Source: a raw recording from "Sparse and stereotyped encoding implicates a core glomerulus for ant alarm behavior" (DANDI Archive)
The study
The authors image odour-evoked calcium responses in the antennal lobe, the brain's first smell centre, of living clonal raider ants (Ooceraea biroi). They ask how alarm pheromones are represented across glomeruli and how alike this is between individuals. The collection covers alarm pheromones, general odorants and a paraffin oil control; this is one recording of many, not chosen for what it shows.

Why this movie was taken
It tests the alarm pheromone 4-methyl-3-hexanol (3%), given from 2.3 to 7.3 s, in a worker 91-98 days into adulthood. Olfactory sensory neurons express GCaMP6s (ObirOrco-QF2, 15xQUAS-GCaMP6s; also ie1-DsRed), brighter when calcium rises. Right antennal lobe; up is lateral, right is anterior, though the picture may be rotated or mirrored. Left panel: fluorescence, dim planes brightened. Right panel: rise over the first two volumes, black 0% or less to white +199%; falls are not shown, and movement or depth drift can cause speckle, patches or bright edges. Maximum projection of 8 of 33 planes (35-140 µm deep, 15 µm apart), so depth is lost. Sideways movement was corrected, bleaching was not. Two-photon; 40 volumes, about 1.2 s apart, 0 to 47.18 s; 0.385 µm per pixel.

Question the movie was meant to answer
Does fluorescence in the antennal lobe change around the odour pulse, and if so where, when and for how long?

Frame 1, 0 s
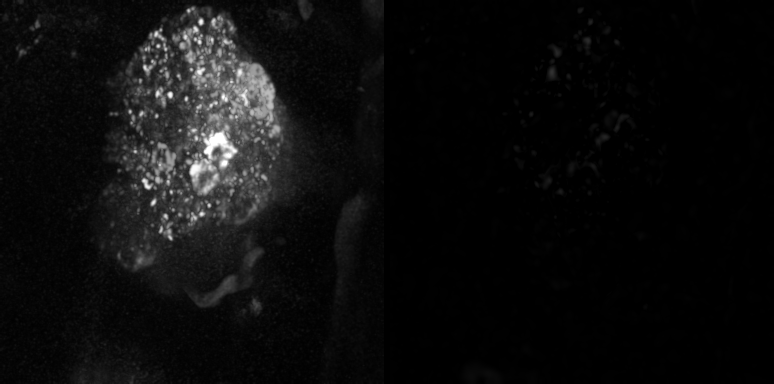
The antennal lobe is resting before the odour arrives. Its input comes from olfactory sensory neurons in the antenna, whose axons carry GCaMP6s here. From work in other insects and in this ant, axons of neurons with the same receptor gather in a glomerulus, where they contact projection neurons and local interneurons; clonal raider ants have about 500 glomeruli. When an odorant opens the Orco-containing receptor channels, spikes reach the axon terminals, calcium enters and GCaMP6s brightens, so this movie reads the lobe's input rather than its output. The pulse of 4-methyl-3-hexanol will test which glomeruli that input reaches and how long it lasts.

At rest, the labelled axons already outline the lobe, with rounded glomeruli packed along one margin and two much brighter, ring-like ones near the centre. Their brightness could mean dense terminals, more indicator or higher resting calcium, and one frame cannot separate these. The many small bright specks are probably indicator clumps or autofluorescent granules, since they are smaller than the rounded glomeruli. The change map is almost black, and its faint flecks and curved edges fit noise or slight movement between the baseline volumes, so no glomerulus is clearly responding yet.

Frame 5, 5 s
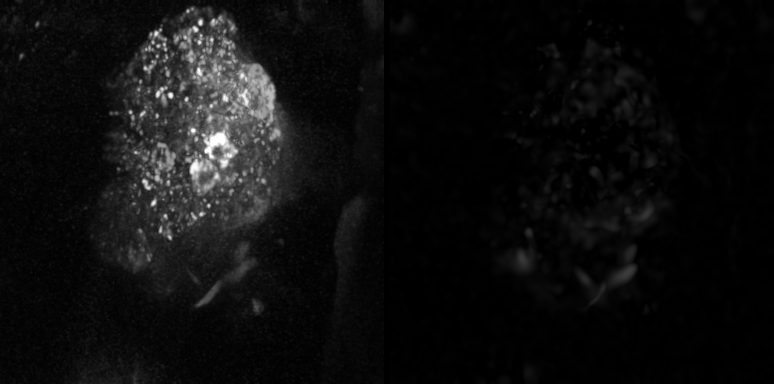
The odour has now been on for about 2.7 s, yet no glomerulus shows a clear calcium rise. The two bright ring-like glomeruli and the packed ones along the margin look much as they did at rest. The strongest patches on the change map lie at one end of the lobe and along thin strands just outside it. Some of these were already there at 1-2 s, before the pulse began, and the strands change outline as if different parts were passing through the imaged planes. Brain movement in depth therefore explains them better than odour-driven input.

By 5 s, fainter patches have also spread through the lobe itself. Weak calcium entry into many axon terminals is possible, but these patches do not match whole glomeruli and appear along with the movement.

Odour may still be reaching the antenna, or 4-methyl-3-hexanol may drive only a few glomeruli, perhaps outside the planes shown. A real response should hold its place and outlast this flicker.

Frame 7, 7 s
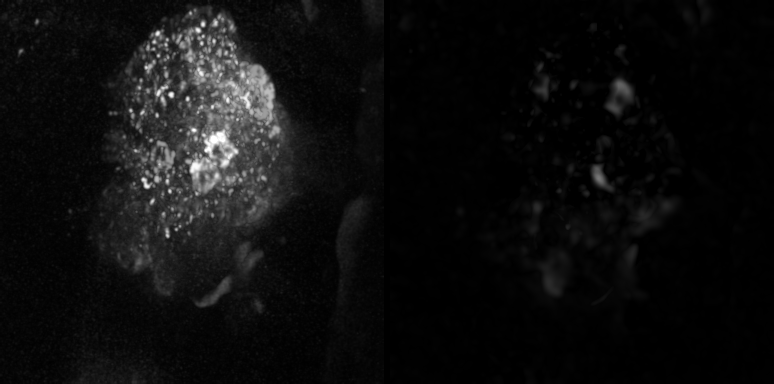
Calcium now seems to be rising in the axon terminals of a few glomeruli, near the end of the pulse. A crescent beside the lower of the two bright central glomeruli becomes distinct at 6 s and strengthens in the same place at 7 s. By 7 s a second patch has appeared just inward of the packed marginal glomeruli. It is about as large as a glomerulus and has a dimmer centre, as if terminals fill mainly its outer part.

Such sparse, compact rises fit 4-methyl-3-hexanol opening only one or a few receptor types, each sending axons to its own glomerulus. The delay probably combines odour travel to the antenna with slow calcium build-up and indicator response.

Movement is not excluded: the lower end of the lobe and the strands outside it are still changing outline, and a depth shift could expose the edge of a bright glomerulus. The second patch, seen in one volume only, still has to persist.

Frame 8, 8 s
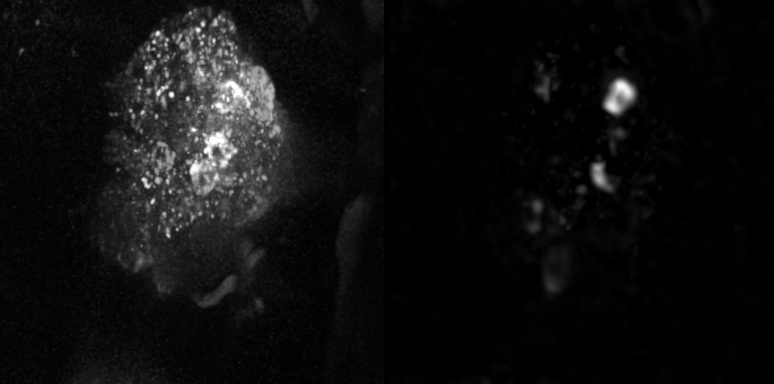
Calcium has risen sharply in the axon terminals of one glomerulus, just inward of the packed marginal group. The patch first seen at 7 s keeps its place and shape, but its average rise has more than tripled, from about +30% to +106%, and it nears the top of the scale in places (almost three times baseline). The glomerulus also shows in the fluorescence itself, as a bright arc. Meanwhile the strands outside the lobe have faded from the map, so a depth shift no longer explains this rise well. Its darker core persists, consistent with sensory terminals concentrated in the outer part.

The pulse ended about a second ago, yet the signal grew. Late arrival of odour at the antenna, residual calcium and slow GCaMP6s probably all contribute.

The crescent by the lower central glomerulus nearly doubles in the same volume, to about +86%. It rises together with the main response and keeps its outline, which favours a second, weaker input, though it could be a partly imaged glomerulus. Fainter patches, including a paired one lower in the lobe, remain uncertain. Most of the lobe stays quiet, so the input is sparse in these planes.

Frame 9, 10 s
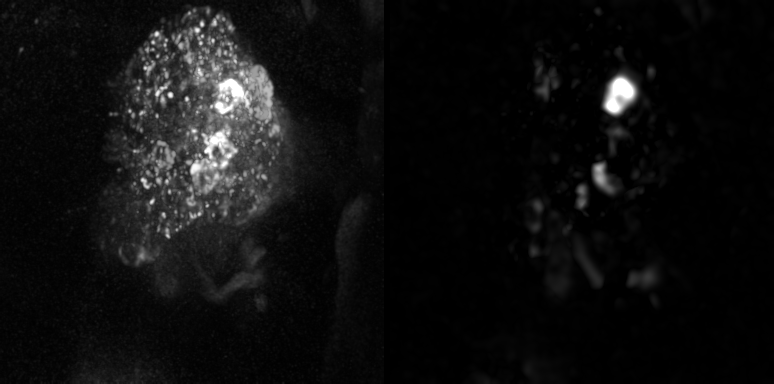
Calcium is still climbing in the axon terminals of the strongly responding glomerulus, more than two seconds after the nominal end of the pulse. Nearly half of its strongly responding area now exceeds the top of the scale, so fluorescence there has at least roughly tripled and the true peak is hidden. Its core has brightened too but still lags the rim, so it probably contains some terminals or picks up light from the rim. The rise began only 4-5 s after the valve time, and a second trial of this odour in this ant shows the same delay. In related recordings from this species, responses were also typically absent from the first five volumes (PMC11265976). Odour therefore probably reaches the antenna late and is still driving the neurons now, with slow GCaMP6s adding to the lag.

The crescent by the lower central glomerulus has levelled off while the stronger signal keeps rising, so the two inputs differ in time course as well as size.

The strands beyond the lower lobe have changed outline again, so depth movement has returned. The strong glomerulus keeps its place and shape regardless, which supports real calcium entry. A small paired spot beside the crescent, barely visible at 8 s, has now roughly doubled; it could be a weak input or displaced tissue.

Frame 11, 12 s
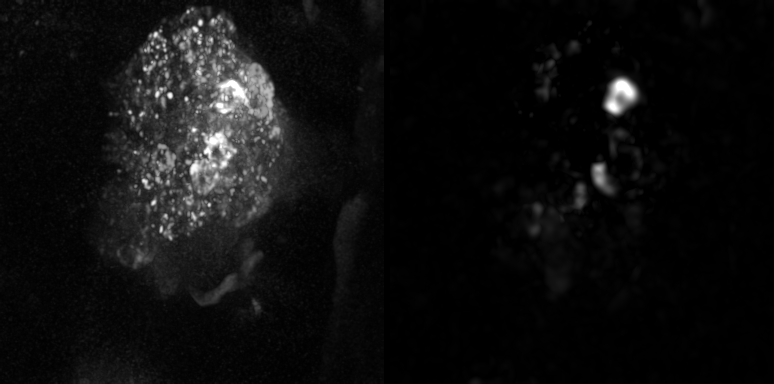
Calcium in the axon terminals of the strongly responding glomerulus has begun to fall, putting its peak near 10 s, about 2-3 s after the pulse ended. At 11 s less of it exceeds the top of the scale, and by 12 s only parts of the rim do, with the darker core clear again. Its place and outline hold, so falling calcium explains this better than a depth shift. Odour is probably leaving the antenna and firing slowing, while pumps and exchangers remove calcium faster than it enters; slow GCaMP6s stretches the decline.

The crescent barely changes, so its weaker input is on a plateau. The paired spot beside it stays put through 12 s while the strands outside the lobe change and fade from the map. That favours a weak input there. In a second trial of the same odour in this ant, a crescent and a spot appear at nearly the same places with similar onsets, which is hard to explain by chance movement. A faint ring beside the central pair, seen only at 12 s, looks more like a movement edge.

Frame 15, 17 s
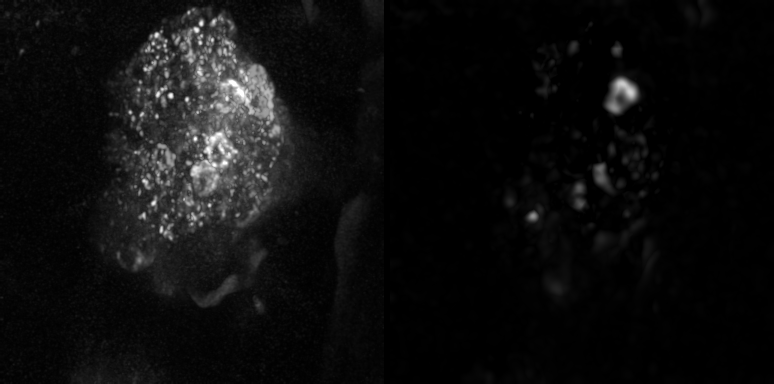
The strongly responding glomerulus holds its calcium on a plateau until 16 s, more than eight seconds after the pulse, and then loses about a third of its signal in one volume at 17 s. From 12 to 15 s it hardly falls at all, and at 16 s it dims a little. At 17 s its whole rim is below the top of the scale, though still well above baseline. A plateau this long probably means that lingering odour keeps the sensory neurons firing, or that calcium is cleared slowly from loaded terminals; GCaMP6s decay, usually a second or two, is unlikely to account for all of it.

The crescent holds its plateau through 16 s and then drops by nearly half at 17 s. New specks and a compact bright spot toward the lower lobe appear in that same volume, and they are granule-sized and scattered, unlike glomerular input. A depth shift therefore probably makes much of this shared step. A second trial of the same odour in this ant shows no such abrupt loss in the strong glomerulus, which supports that reading, although some real clearance may be hidden in it.

The paired spot does not dim with the other two. Its persistence still allows a weak input, but a lasting shift in depth would look similar.

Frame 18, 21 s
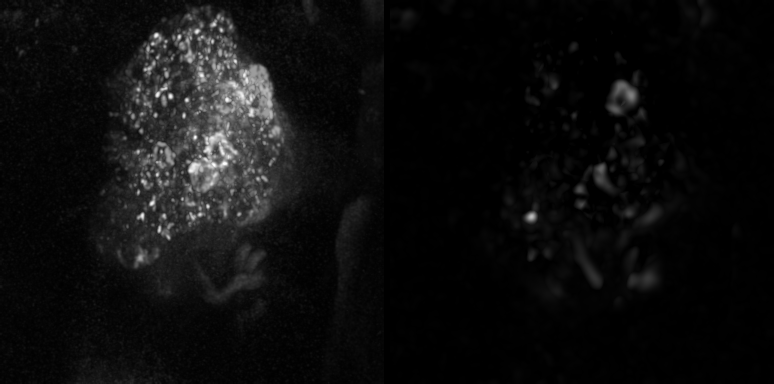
Calcium is falling in the axon terminals of the strongly responding glomerulus, but in uneven steps. The signal is unchanged at 18 s, about 15% weaker at 19 s, and then loses roughly another 40% by 21 s, when its bright arc has also faded in the fluorescence. Its outline holds while only a mid-level ring remains, so the terminals are probably clearing calcium as firing wanes, with depth movement sharpening the steps. It is still about 40% above baseline almost 14 s after the pulse.

The crescent keeps its shape and nearly its brightness through 21 s, so the two signals do not fall together here. A weaker input could be outlasting the stronger one, but a lasting depth shift that exposes the edge of the lower central glomerulus would also look this steady.

The compact spot toward the lower lobe brightens at 18 s and then persists. Being granule-sized, it is more likely a speck moved into an imaged plane than a late input. The paired spot fades slightly, and the strands outside the lobe keep shifting. Its gradual fade would suit a weak input, but movement still leaves that uncertain.

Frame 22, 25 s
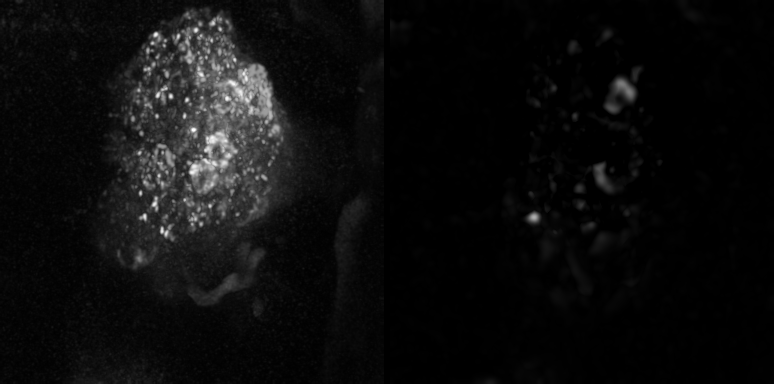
Calcium in the axon terminals of the strongly responding glomerulus is now falling only very slowly, so the steeper drop around 17-21 s has given way to a shallow tail. Its ring stays near mid-level and dims only slightly by 25 s, almost 18 s after the pulse. Some sensory neurons are probably still firing to residual odour, or the terminals are extruding the last of their calcium slowly. A lasting depth shift could also raise part of this residual, but uncorrected bleaching could not, as it would lower the signal.

The crescent does not decay either: it lengthens at 23 s, shrinks and dims at 24 s, and lengthens again at 25 s. Input to a glomerulus is unlikely to reshape it this way, so movement of the lower central glomerulus's edge explains at least part of it. The paired spot fades a little, while the compact spot stays bright, consistent with a displaced granule.

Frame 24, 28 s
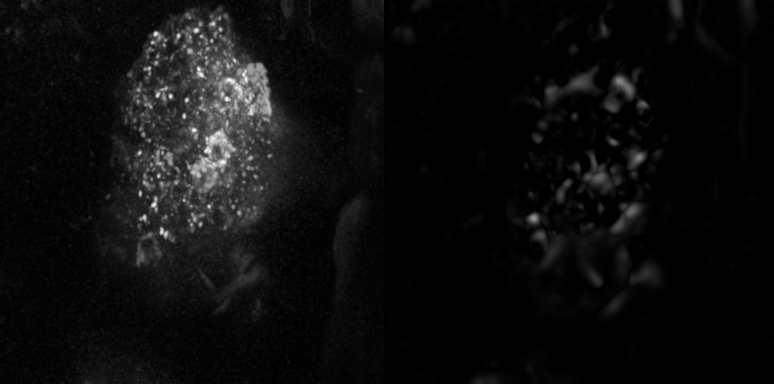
The brain shifts abruptly at 28 s, and this movement, rather than new odour input, explains most of the change. At 27 s the map is quiet apart from the known signals, but one volume later patches appear throughout the lobe and beyond it. The lobe's outline narrows, the lower central glomerulus loses its clear ring, and the strands outside the lobe change shape together. Sensory input would not redraw non-glomerular structures, so different tissue has probably entered the imaged planes, perhaps pushed by muscle or gut contraction.

The strongly responding glomerulus probably continues its shallow tail: its average signal, about a third above baseline, is unchanged at 27 s and at 28 s, about 21 s after the pulse. Its core, however, drops almost to baseline at 28 s while the rim stays bright, a change that cannot be separated from the shift.

The crescent shortens and thickens at 27 s, then breaks into irregular patches at 28 s. Its shape this late therefore cannot be read as calcium alone, but this does not count against its early rise, which began around the odour and recurs in a second trial.

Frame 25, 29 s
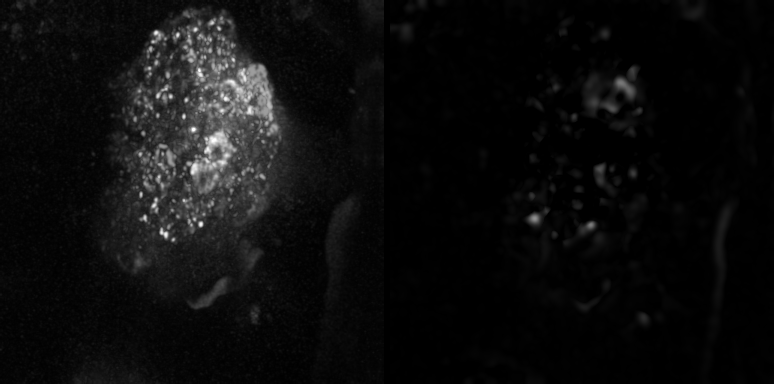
The brain has largely moved back by 29 s, so the burst of patches at 28 s was displacement and not a second wave of odour input. Nearly all of them vanish within one volume, faster than GCaMP6s in loaded terminals would be expected to dim, while the lobe widens again and the bright central pair regains a clear ring. The return is incomplete: the strands outside the lobe have become a single curved band, and a long edge far beyond the lobe now shows on the map.

The strongly responding glomerulus keeps its ring and dark core through this jolt, only a little dimmer, so its sensory terminals probably still hold some extra calcium about 22 s after the pulse. A faint halo on its inner side is new and more likely displaced tissue than a neighbour being recruited.

The crescent re-forms in its old place, but shorter and dimmer. It follows the tissue's position, which again favours movement as a contributor. The compact spot persists, as a displaced granule could.

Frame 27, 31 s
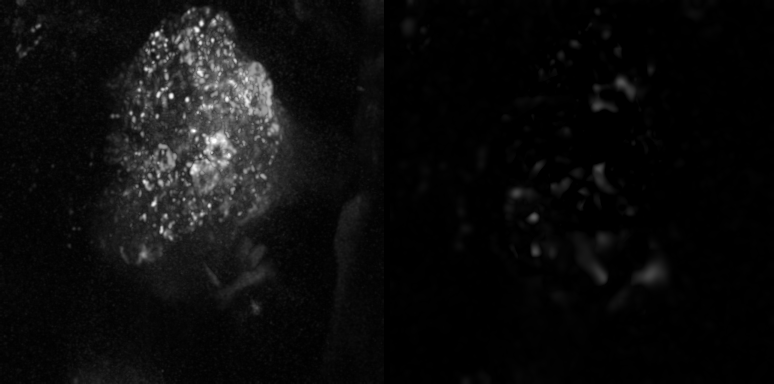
The brain settles at 30 s, and two signals still stand out: the ring of the strongly responding glomerulus and the crescent. The scattered patches and the long outer edge nearly vanish from the map, so these were mostly displacement. The ring is as bright as at 29 s, about 30% above baseline on average, so its sensory terminals may still hold extra calcium about 23 s after the pulse. Yet its outline has changed: a lobe has joined it on the inner side, where the halo lay, and the former core is at baseline. The tissue is therefore not fully back in place, and part of this ring is probably displaced tissue.

The crescent's persistence in this quiet volume allows a long-lasting weak input, though a remaining depth offset could also produce it. The compact spot dims, as a displaced granule would.

At 31 s the brain moves again: the strands beyond the lower lobe redraw and scattered patches return. The ring loses half its signal and breaks into separate arcs in that same volume, so falling calcium and a changed depth cannot be told apart. The crescent barely changes.

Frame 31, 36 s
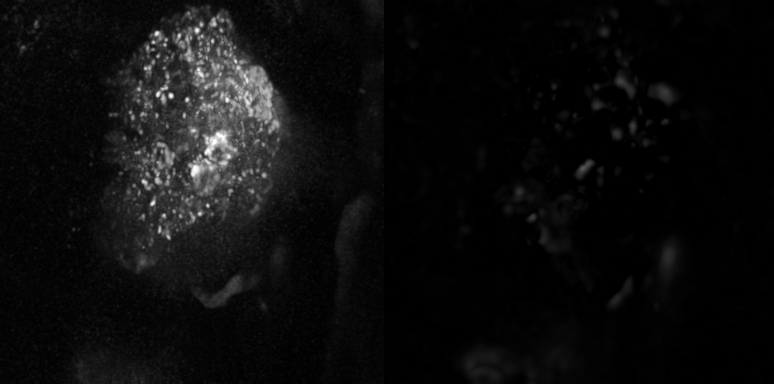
The strongly responding glomerulus shows only a small residue, and whether its sensory terminals still hold calcium 28 s after the pulse is doubtful. Its arcs partly rejoin at 33 s and stay level through 35 s, but the average signal does not recover: it remains near 15% above baseline, about half of that at 30 s. The loss at 31 s therefore lasted, either because calcium had cleared or because the tissue settled at another depth. The signal also lies inward of the former core, which favours a lasting offset for much of it.

The brain jolts again at 36 s: the ring fragments, patches appear by the packed marginal glomeruli and beyond the lobe, and the strands redraw. The crescent, which had thickened by 35 s, nearly disappears from its place in that volume, while a slanted patch appears just inward of it. Calcium would not relocate like this, so displaced tissue shapes this late signal, whatever weak input the crescent carried earlier.

Two small spots between ring and crescent, present from 33 s, are more probably displaced granules than newly recruited glomeruli.

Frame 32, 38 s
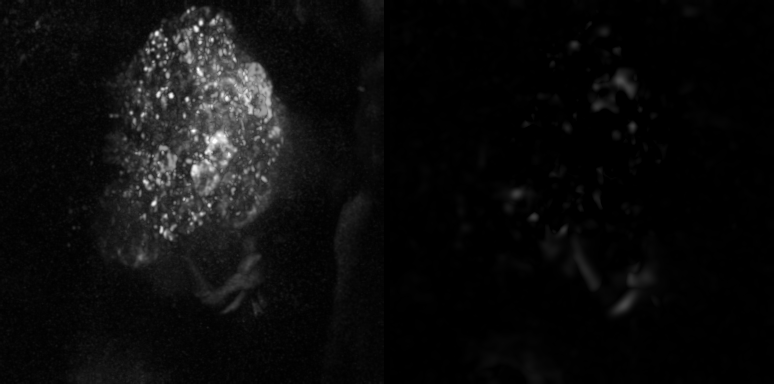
The strongly responding glomerulus shows a ring around a dark centre again at 38 s, uneven and with its brightest part on one side. Its average signal returns to about the level before the jolt, so the break-up at 36 s was mostly displacement, not the terminals finally emptying of calcium. This ring is not the one seen during the response, however: its dark centre lies inward of the original core, which is at baseline. A small residue about 31 s after the pulse remains possible, from slow clearance or sparse continued firing, but a lasting depth offset explains this changed outline better.

The brain has only partly returned. The patch by the packed marginal glomeruli and the slanted patch near the central pair largely vanish, and the lower central glomerulus regains its rounded outline. Yet the strands outside the lobe now look branched, with a band reaching back toward it, so a different depth is probably being sampled there.

The crescent does not return with the ring; only faint fragments lie near its place. Either its weak input has ended or its tissue is still displaced. The two small spots between them persist, as displaced granules could.

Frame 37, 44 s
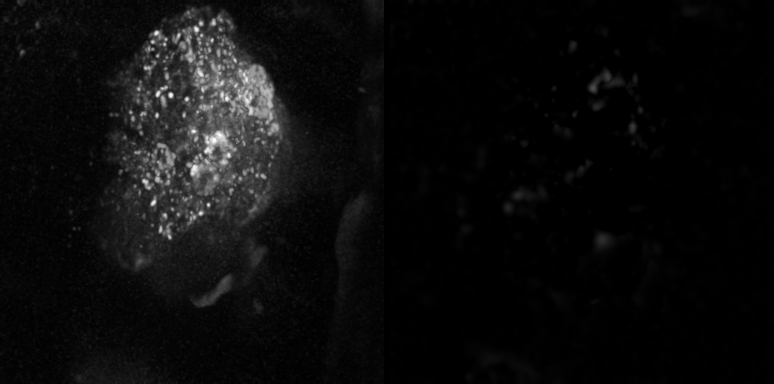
The strongly responding glomerulus no longer gives a signal that can be read as calcium in its sensory terminals about 36 s after the pulse. Its level hovers low, within 10-15% of baseline on average. The brightest part moves from one side of the rim to the other between 38 and 40 s, so that the signal lies about 5 µm inward of the original response, and by 44 s only a broken arc and a separate fragment remain. Calcium leaving one set of terminals would not brighten the opposite side, so depth movement probably shapes most of this residue. The thinning at 44 s could be either clearance or movement.

The strands outside the lobe support continued movement: they change from a branched form to a curved band by 40-41 s and a short segment by 44 s, while most of their signal leaves the map.

A faint, narrow sliver of the crescent returns to its place at 40-42 s and is gone by 44 s, when small slanted fragments lie nearby; this is too weak and brief to show continuing input. No other glomerulus shows a sustained new rise, so there is no sign of late recruitment.

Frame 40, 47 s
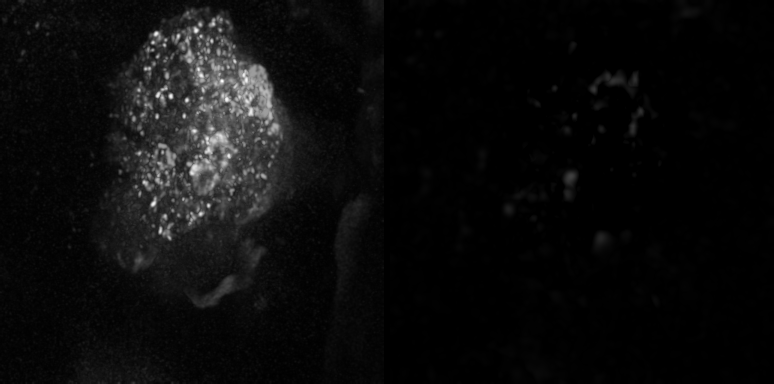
The strongly responding glomerulus ends the recording close to baseline, only about 5% above it on average, and what remains does not resemble its response. A faint, broken arc stays in place from 44 to 47 s, and its pieces join up slightly rather than fade. The arc lies along one edge of the former response, whose core has been at baseline since about 30 s. A lasting depth offset therefore explains it better than retained calcium about 40 s after the pulse, though a trace cannot be excluded.

The brain moves again at 45-46 s: the strands outside the lobe redraw and appear on the map, then largely leave it at 47 s. A compact spot beside the lower central glomerulus brightens through 47 s, after the strands have gone. It is small and appears during movement, so displaced tissue is likelier than late input.

Overall, these planes show one strong input, rising from 7 s, peaking near 10 s and mostly decayed by about 21-25 s. The crescent, rising from 6 s to a plateau at 8-16 s, is probably a second, weaker input, because it recurs in the same place at nearly the same time in another trial of this odour in this ant. Only its late persistence and reshaping are doubtful.

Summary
In this antennal lobe, axon terminals of olfactory sensory neurons carry GCaMP6s, so the movie reads input to the glomeruli. At rest (0 s), two central glomeruli stand out and the later responder is inconspicuous. During 4-methyl-3-hexanol (2.3-7.3 s), only weak, movement-prone signals appear until about 6 s. Then calcium rises in two places. A crescent beside the lower central glomerulus appears at 6 s and holds a plateau near +80-90% from 8 to 16 s. One glomerulus just inward of the packed marginal group appears at 7 s and peaks near 10 s at about +160% on average, reaching three times baseline or more in places. It holds a plateau from 12 to 15 s, drops in steps at 17 and 21 s, partly through depth movement, and leaves a tail of 30-40% to about 30 s. Late arrival and lingering of odour, continued firing and slow calcium clearance probably all shape this. Brain movements, notably at 28, 31 and 36 s, increasingly obscure the residue. From about 30 s the glomerulus's core is at baseline and the remaining ring lies displaced inward, so retained calcium is doubtful.

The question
Yes, fluorescence changes around the pulse. One glomerulus clearly responds: it first appears at 7 s, is sharp at 8 s, peaks near 10 s, and is still above baseline at 25 s before becoming inseparable from movement. The crescent is probably a second input. A second trial of this odour in the same ant repeats both, at the same places with nearly the same onsets, along with a faint paired spot beside the crescent. Another ant given this odour also shows several sparse responses that start at about 7-10 s and decay over 10-15 s. The first signals come about 4 s after the nominal valve time, so delivery to the antenna is probably slow. The exact onset, true peak and end remain uncertain because of movement, the 1.2 s sampling and the capped scale. Only 8 of 33 planes are shown, so other glomeruli could have responded. Without the matching paraffin oil control, odour cannot be fully separated from other effects of the air stream.

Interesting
1. The two inputs may be tuned differently. In this ant, 4-methyl-3-heptanone raises the crescent but gives no clear rise in the strong glomerulus. That resembles the published broad and alcohol-selective "panic glomeruli", PGb and PGa (PMC11265976), but matching them is my guess. I am fairly confident of the difference, less of the identity. Repeated trials of both odours, with all planes and glomerular landmarks, would test it. The rim-brighter-than-core pattern seen here is not clear in the second trial, so it may reflect sampling depth rather than where terminals lie.

2. The calcium signal outlasts the pulse by many seconds, here and in the other two 4-methyl-3-hexanol recordings compared. This could prolong an alarm signal, or merely reflect late and lingering vapour. I am confident it persists to about 21-25 s, but unsure why. Measuring odour at the antenna with a photoionisation detector, alongside sensillum recordings, would separate these.

3. The two central glomeruli dim through the recording, the upper by about 10% by 10 s and a third by the end and the lower by about a quarter, while the marginal glomeruli lose less than 5%. The second trial repeats this from a similar starting brightness, so the loss recovers between trials and permanent bleaching is an unlikely sole cause. A scan-onset response decaying to rest, inhibition or depth drift remain possible, and the map hides falls. I have moderate confidence in the dimming, low in its cause. Odour-free and paraffin oil trials with a longer baseline, finer depth sampling and DsRed as reference would test it.

